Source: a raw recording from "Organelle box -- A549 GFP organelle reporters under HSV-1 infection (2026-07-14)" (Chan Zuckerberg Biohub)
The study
Live A549 human lung adenocarcinoma cells, each well carrying one GFP-tagged organelle marker, were left uninfected or given mCherry-tagged herpes simplex virus 1 (HSV-1) at MOI 3 and imaged on a spinning-disk confocal every 3 h.

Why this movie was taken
It is one of 32 infected fields (wells C1, D1) filmed with this marker, alongside 16 uninfected fields (A1, B1); the collection surveys organelles during infection, and this field was not chosen for what it shows. Top left: GFP-tagged NCLN, an endoplasmic reticulum marker (maximum projection, which may not span the cells' whole depth). Top right: label-free phase, one plane. Bottom left: viral mCherry, which fills infected cells, one plane. Bottom right: Hoechst (DNA), one plane. Seven frames: 0, 3, 6, 9, 12, 15 and 18 h after virus addition; 0.351 µm per pixel. Fluorescence is reduced in size, shown at fixed contrast with gamma 0.7; the brightest parts can saturate. Bleaching, drift and focus are uncorrected. Cells can move, divide or detach unseen between frames. Fields of one well may overlap and are not independent replicates.

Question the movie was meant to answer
Do the ER marker, cell shape, nuclear DNA stain and viral mCherry signal change over 18 h after virus addition, and if so when and in which cells?

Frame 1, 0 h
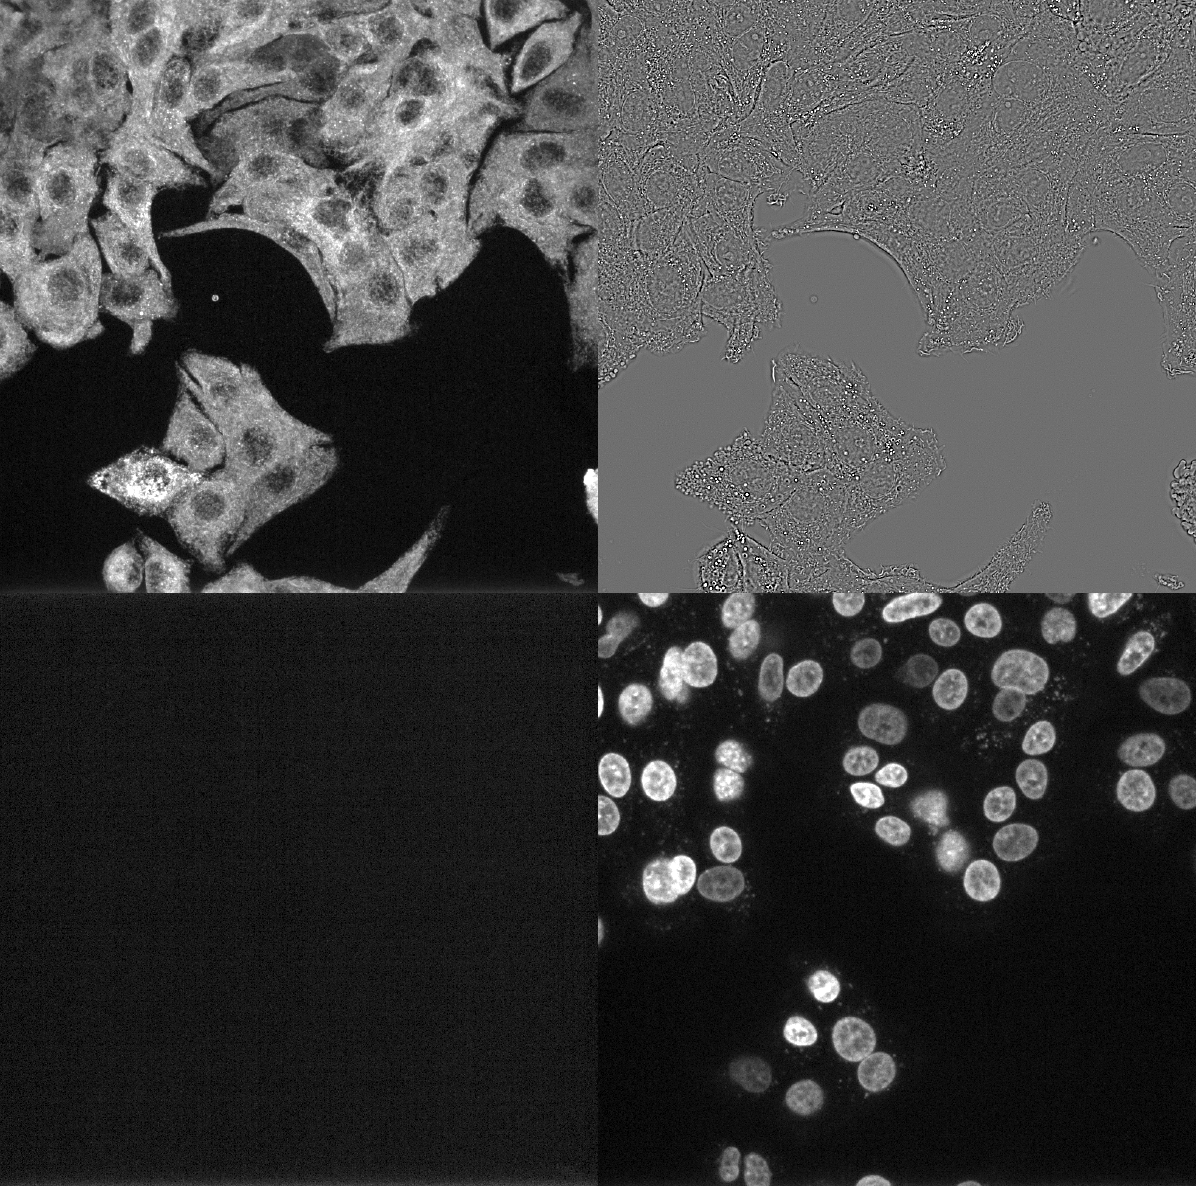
These A549 cells form an epithelial sheet with a free edge, plus a small separate island, and they show no sign of infection yet: viral mCherry is at background everywhere, as expected before viral genes have had time to be expressed. NCLN (nicalin) is an ER membrane protein that, from other work, belongs to a complex at the Sec61 translocon that helps insert multi-spanning membrane proteins. Its signal fills the cytoplasm out to the cell margins, is often denser around the nucleus, and leaves the nuclear interior darker. Phase shows flat, well-attached cells, some with long, drawn-out edges bordering open space. Most nuclei are smooth ovals with textured chromatin and dark patches, probably nucleoli.

HSV-1 is known to replicate its DNA in the nucleus, displace host chromatin toward the rim, make its glycoproteins in the ER and send capsids out through the nuclear envelope, which is continuous with the ER. The experiment therefore asks whether ER, nucleus and cell shape change as mCherry appears.

The cells already differ. One island cell has intense, clumped NCLN around dark vacuole-like gaps, and a dim nucleus. Without mCherry, this probably reflects higher marker expression or prior stress, so it cannot be credited to viral gene expression.

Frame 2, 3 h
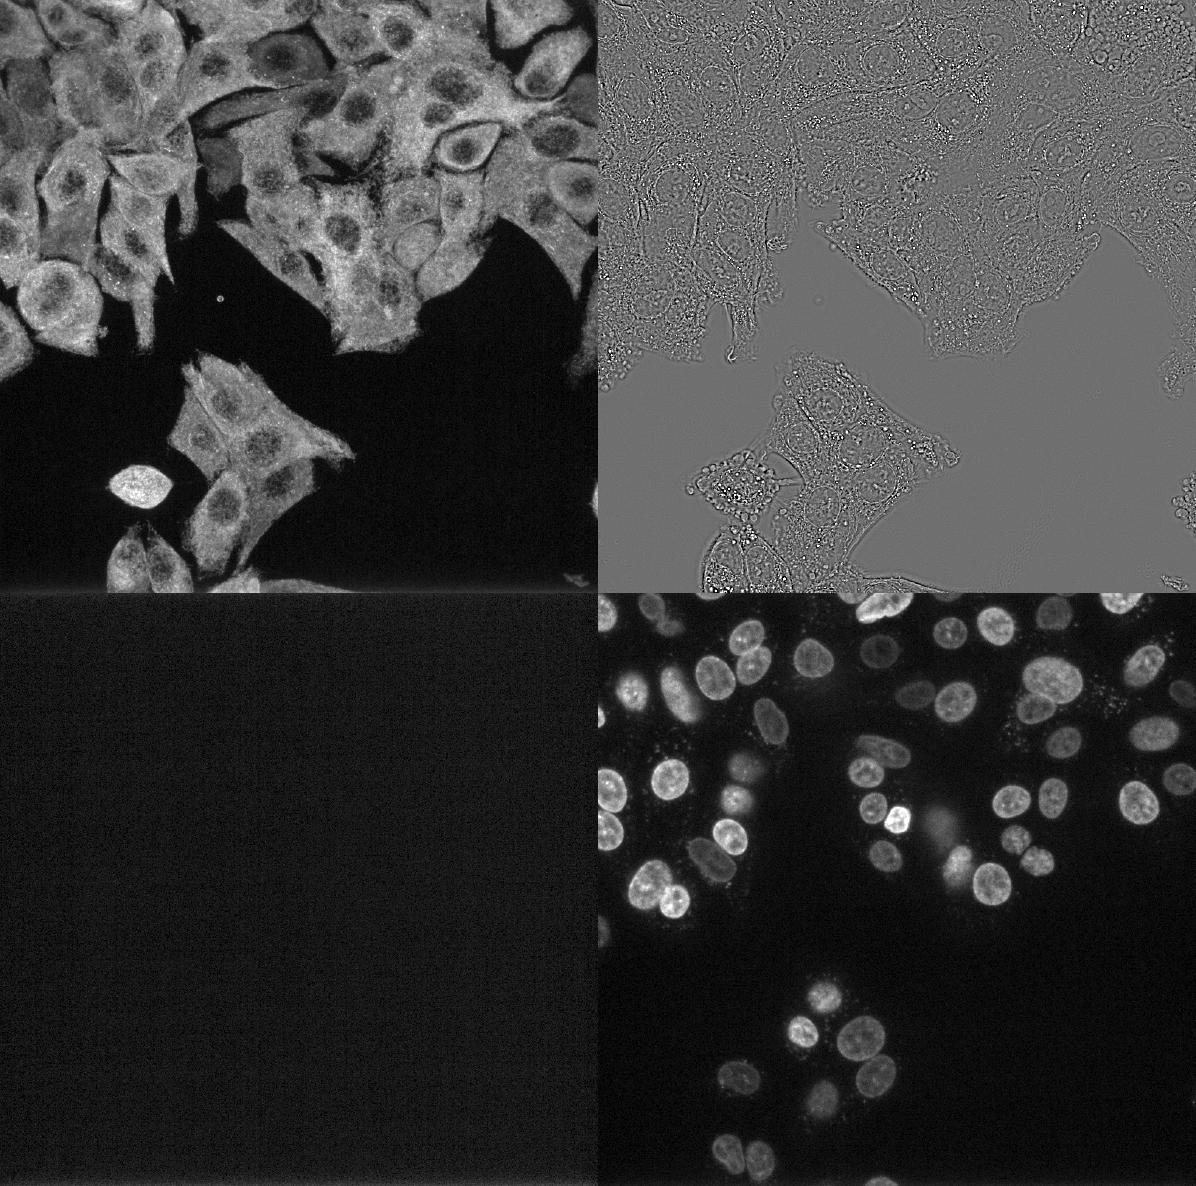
The cells are still in a phase with no detectable viral reporter: mCherry stays at background everywhere. This does not exclude entry or early viral gene expression, since HSV-1 can express its first genes within a few hours and the reporter must also accumulate. Nuclei keep their textured chromatin, with no clear clearing or margination. Many look dimmer in Hoechst, but focus or bleaching could explain that.

The cells are already moving and drawing in. The sheet edge has retracted its long, drawn-out process, and the island cells have partly separated, so NCLN covers slightly less of the field (60% to 58%). Uninfected fields spread over the same interval, so this is not simply ordinary migration; an early effect of infection or of the inoculum is possible. Near the edge, two small, clumpy nuclei lie where one larger nucleus lay before, suggesting an unseen division.

The abnormal island cell has drawn its NCLN into a compact, bright spindle without obvious gaps, while phase still shows a wider, blebbed margin. Its ER has probably withdrawn toward the nucleus. An uninfected field also contains a bright, rounded cell with clumped NCLN, which favours prior stress, though early viral effects cannot be excluded.

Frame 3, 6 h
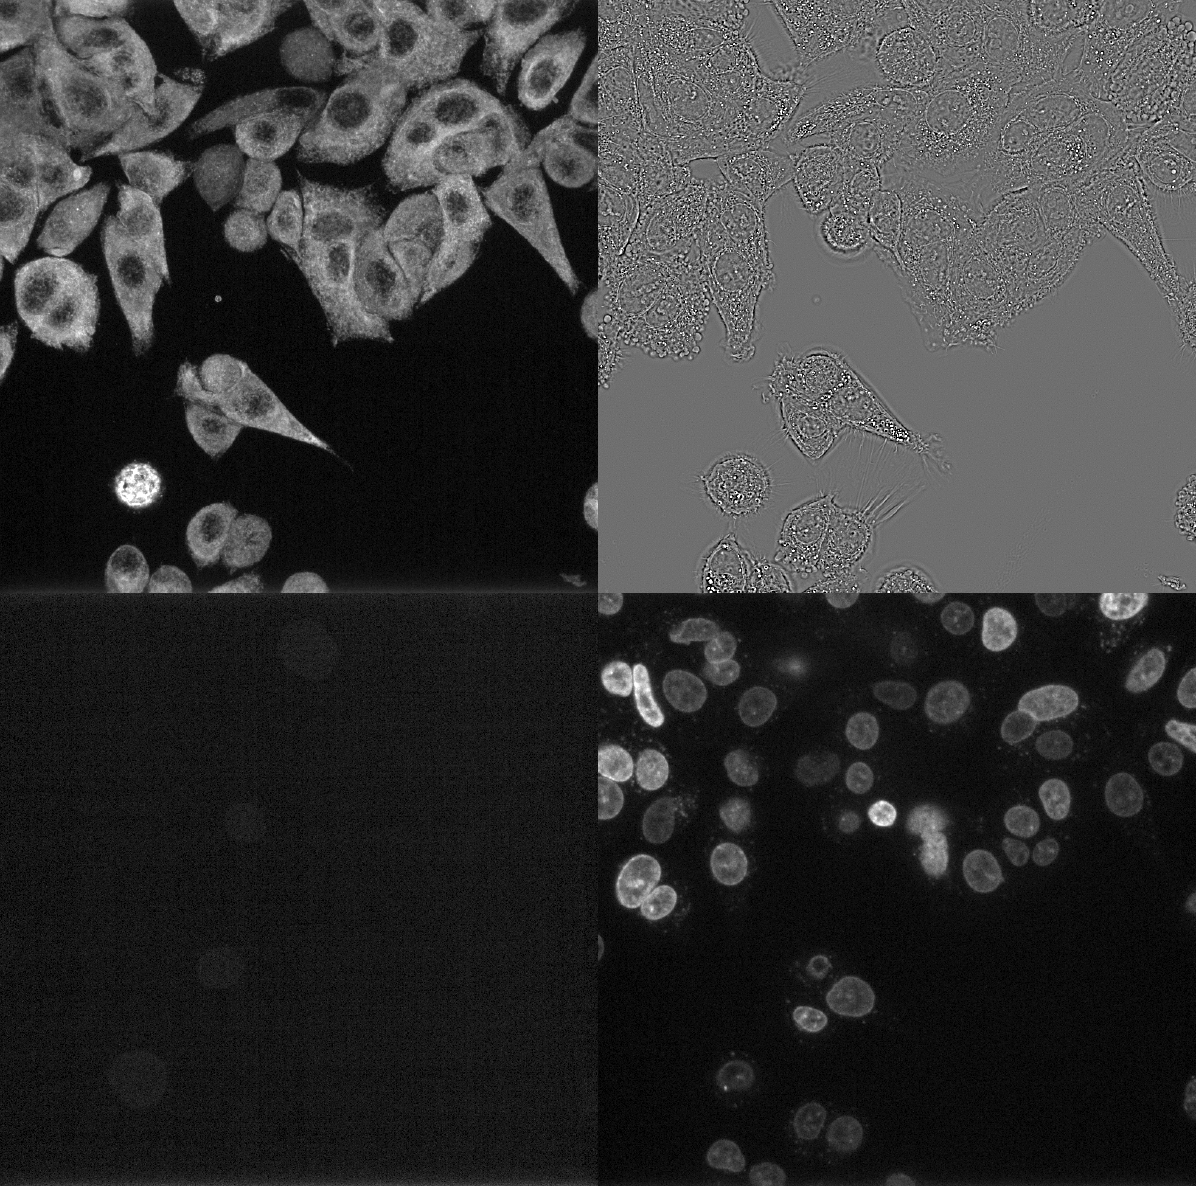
Infection has reached detectable viral reporter expression: mCherry is just above background in four cells. These are the bright, abnormal island cell, the round cell on top of the island, a small round cell at the sheet edge and a round cell within the sheet. The last has weak NCLN, so GFP bleed-through does not explain its signal. Their nuclei are dim in Hoechst, and the one on the island forms a small ring with a dark centre, probably chromatin displaced by viral replication, though focus could contribute. Mostly reporter-negative nuclei have dimmed too, to about 40% of their 0 h Hoechst level, far more than in uninfected fields.

Retraction is broader than mCherry. Gaps open in the sheet and the island splits, leaving retraction fibres that mark former adhesions; NCLN-covered area falls from 58% to 47% of the field, while mCherry marks only about 3% of that area. Uninfected fields keep spreading over these hours, so ordinary contraction is unlikely. HSV-1-infected cells are known to round up (PMC5215335), so mCherry-negative cells may be infected below detection, although a response to the inoculum or to neighbours is possible.

NCLN still fills most cells' cytoplasm. The abnormal cell has rounded and its ER is again clumped around dark gaps; its infection now complicates the earlier stress-only reading.

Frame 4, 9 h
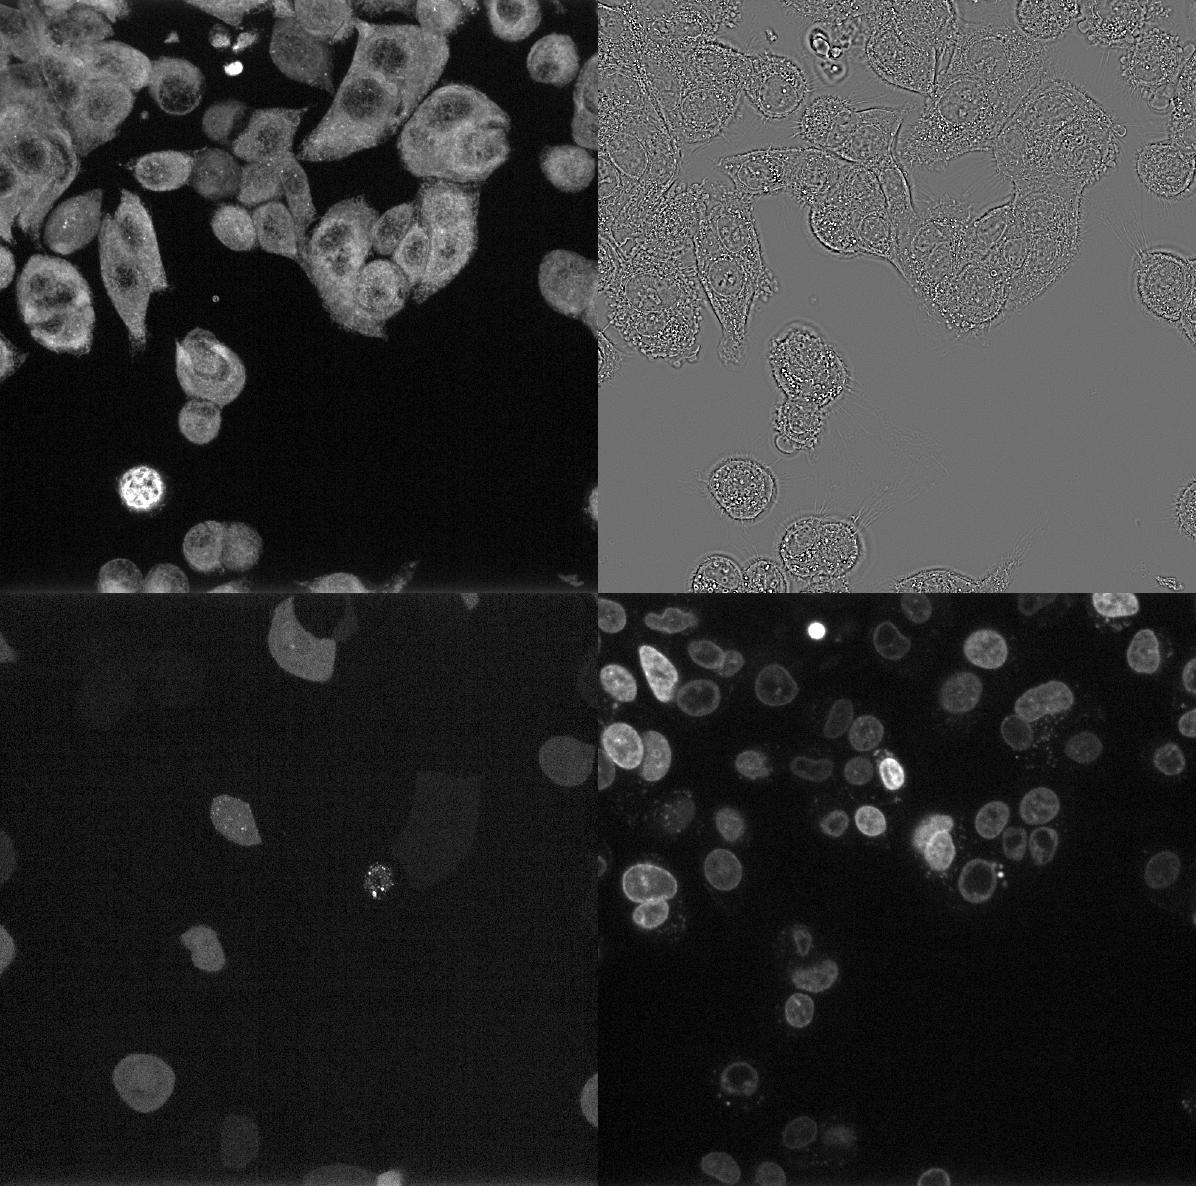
Viral gene expression is now strong and spreading unevenly. The four cells that led at 6 h have much brighter mCherry, and several others now show it, some only faintly, as expected if infections differ in start time or dose. In the abnormal island cell and the bright cells within the sheet and at its edge, Hoechst now outlines the nucleus around a dark interior. This fits replication compartments pushing host chromatin to the rim, and strengthens the earlier reading. One sheet cell has mCherry only as speckles, and these lie inside a nucleus that is itself cleared to a Hoechst rim. They are therefore probably nuclear viral assemblies or reporter aggregates, in a cell whose diffuse reporter is still undetectable.

Retraction continues: the long island cell has pulled in its tail and curls around its infected neighbour, its nucleus bent into a crescent, which suggests wrapping or engulfment. Yet the infected cell within the sheet has become angular, so rounding does not simply track mCherry.

NCLN still fills most infected cells without a shared rearrangement. A condensed, Hoechst-bright body with NCLN-bright fragments is probably an apoptotic cell; it lacks clear mCherry, so infection cannot be blamed.

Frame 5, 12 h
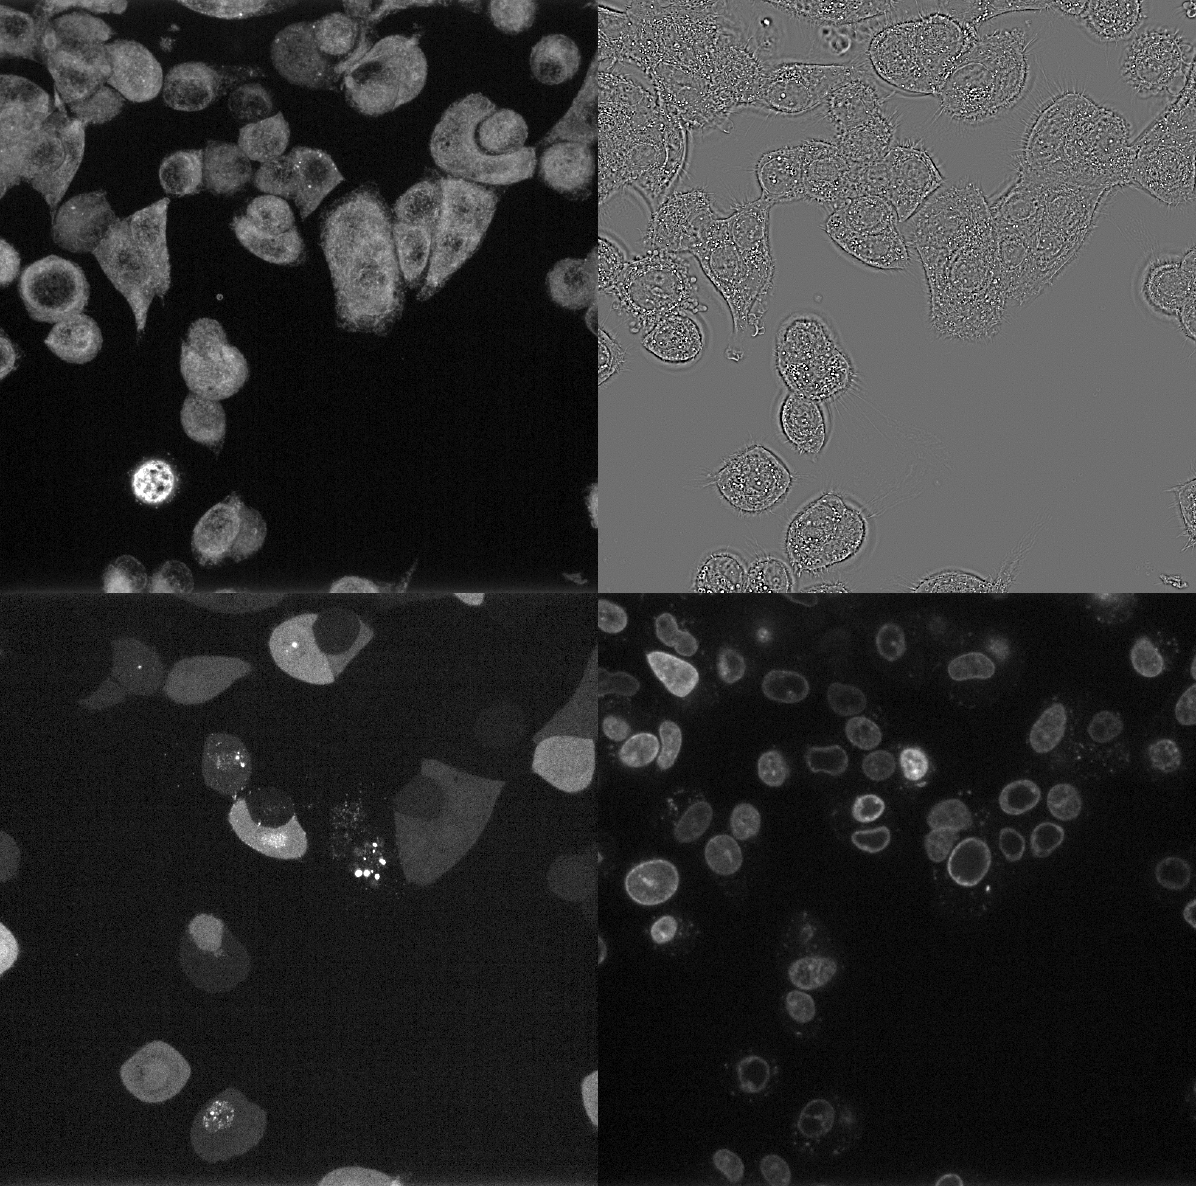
Viral gene expression has spread to more cells, covering almost half of the NCLN area, and strengthened in most that already had it. The faint sheet cells of 9 h are now clearly mCherry-positive, as is the long island cell. Late onset or cell-to-cell spread could explain the new positives.

More nuclei are now Hoechst rims around dark interiors, consistent with viral replication displacing chromatin, and bright mCherry puncta overlie several of them. The speckled sheet cell has changed most. At 9 h NCLN outlined it as a round cell against a larger neighbour with two nuclei; now one NCLN outline encloses all three nuclei, and fine mCherry speckles have appeared over the neighbour's two. Fusion of the two cells would explain this, though close overlap is possible. Diffuse mCherry there is still barely above background, so diffuse reporter and nuclear change are not tightly coupled.

The sheet keeps breaking into compact groups, including mCherry-negative cells. Several cells curve around rounded neighbours, with both positive and negative partners. On the island, however, the enclosed cell now bulges outward and its neighbour's nucleus is oval again, so overlap is likelier than engulfment.

NCLN still follows cell shape; only the abnormal island cell keeps its clumped ER.

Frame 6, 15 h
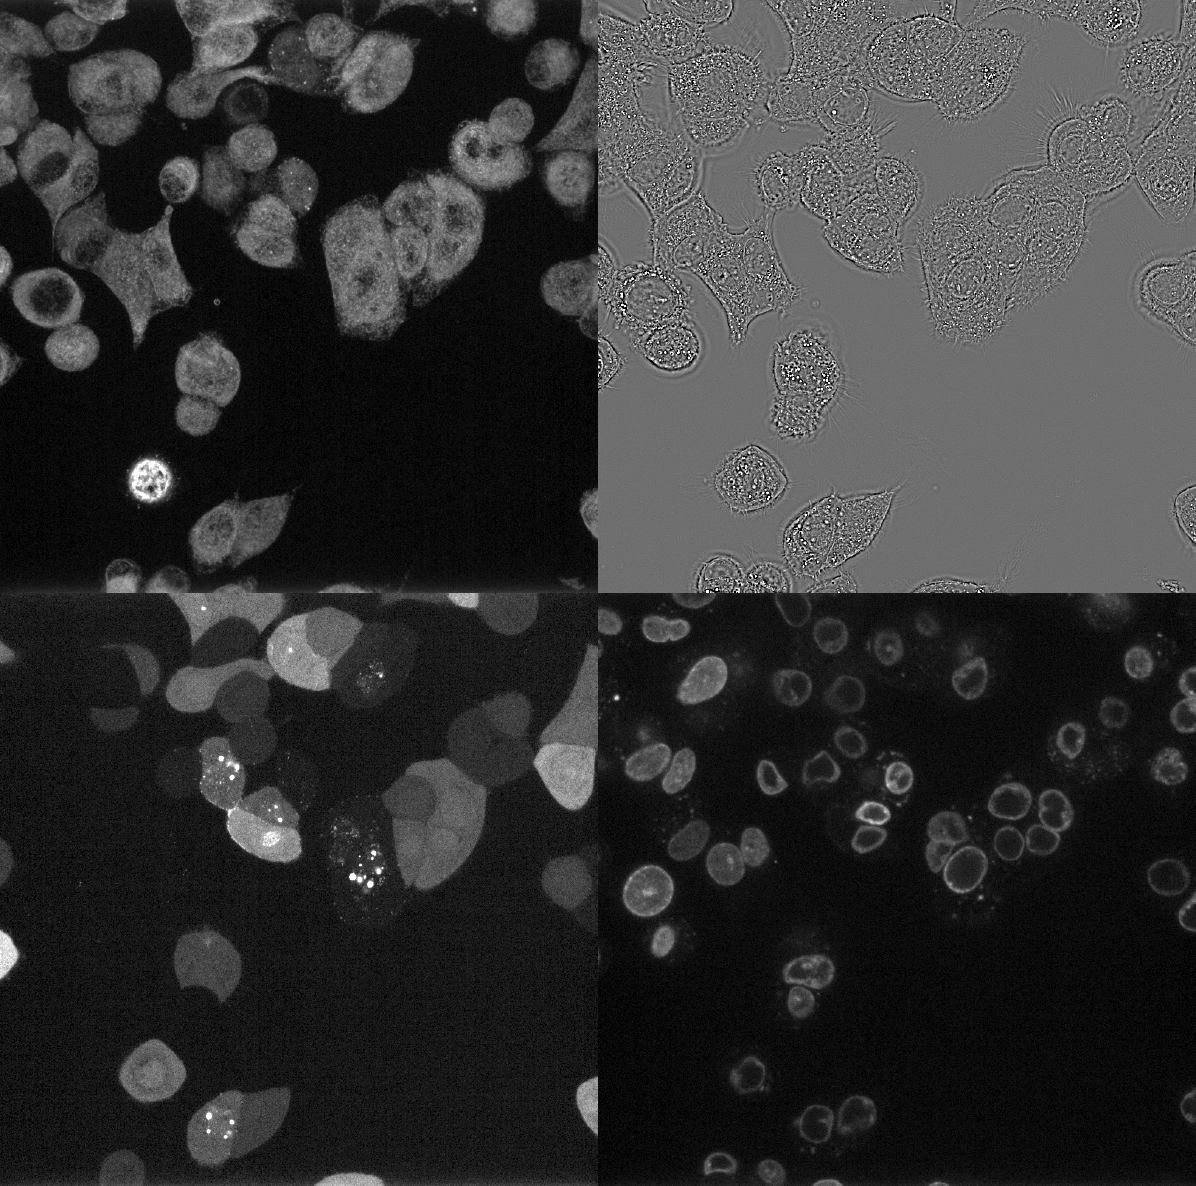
Infection is now advancing through the cells that lagged. Several previously negative or faint sheet cells carry diffuse mCherry, and the contiguous sheet-edge group has brightened. Hoechst rims have replaced textured chromatin in more nuclei, consistent with further replication compartments forming. The large-nucleus cell at the far side of the sheet and some neighbours remain mCherry-negative with textured nuclei, so the population is still unsynchronised.

In some cells mCherry puncta look larger or more distinct as diffuse reporter rises, perhaps from coalescing assemblies. The speckled cell still has little diffuse signal.

On the island, the small bright infected cell is no longer distinct, while its partner has brightened evenly. Detachment plus the partner's own expression, or fusion, could explain this.

A wrapped sheet cell now protrudes beside its neighbour, again favouring overlap. One infected cell of the lowest pair has extended a pointed process, so infection does not force uniform rounding. NCLN still follows cell shape and shows no shared ER rearrangement.

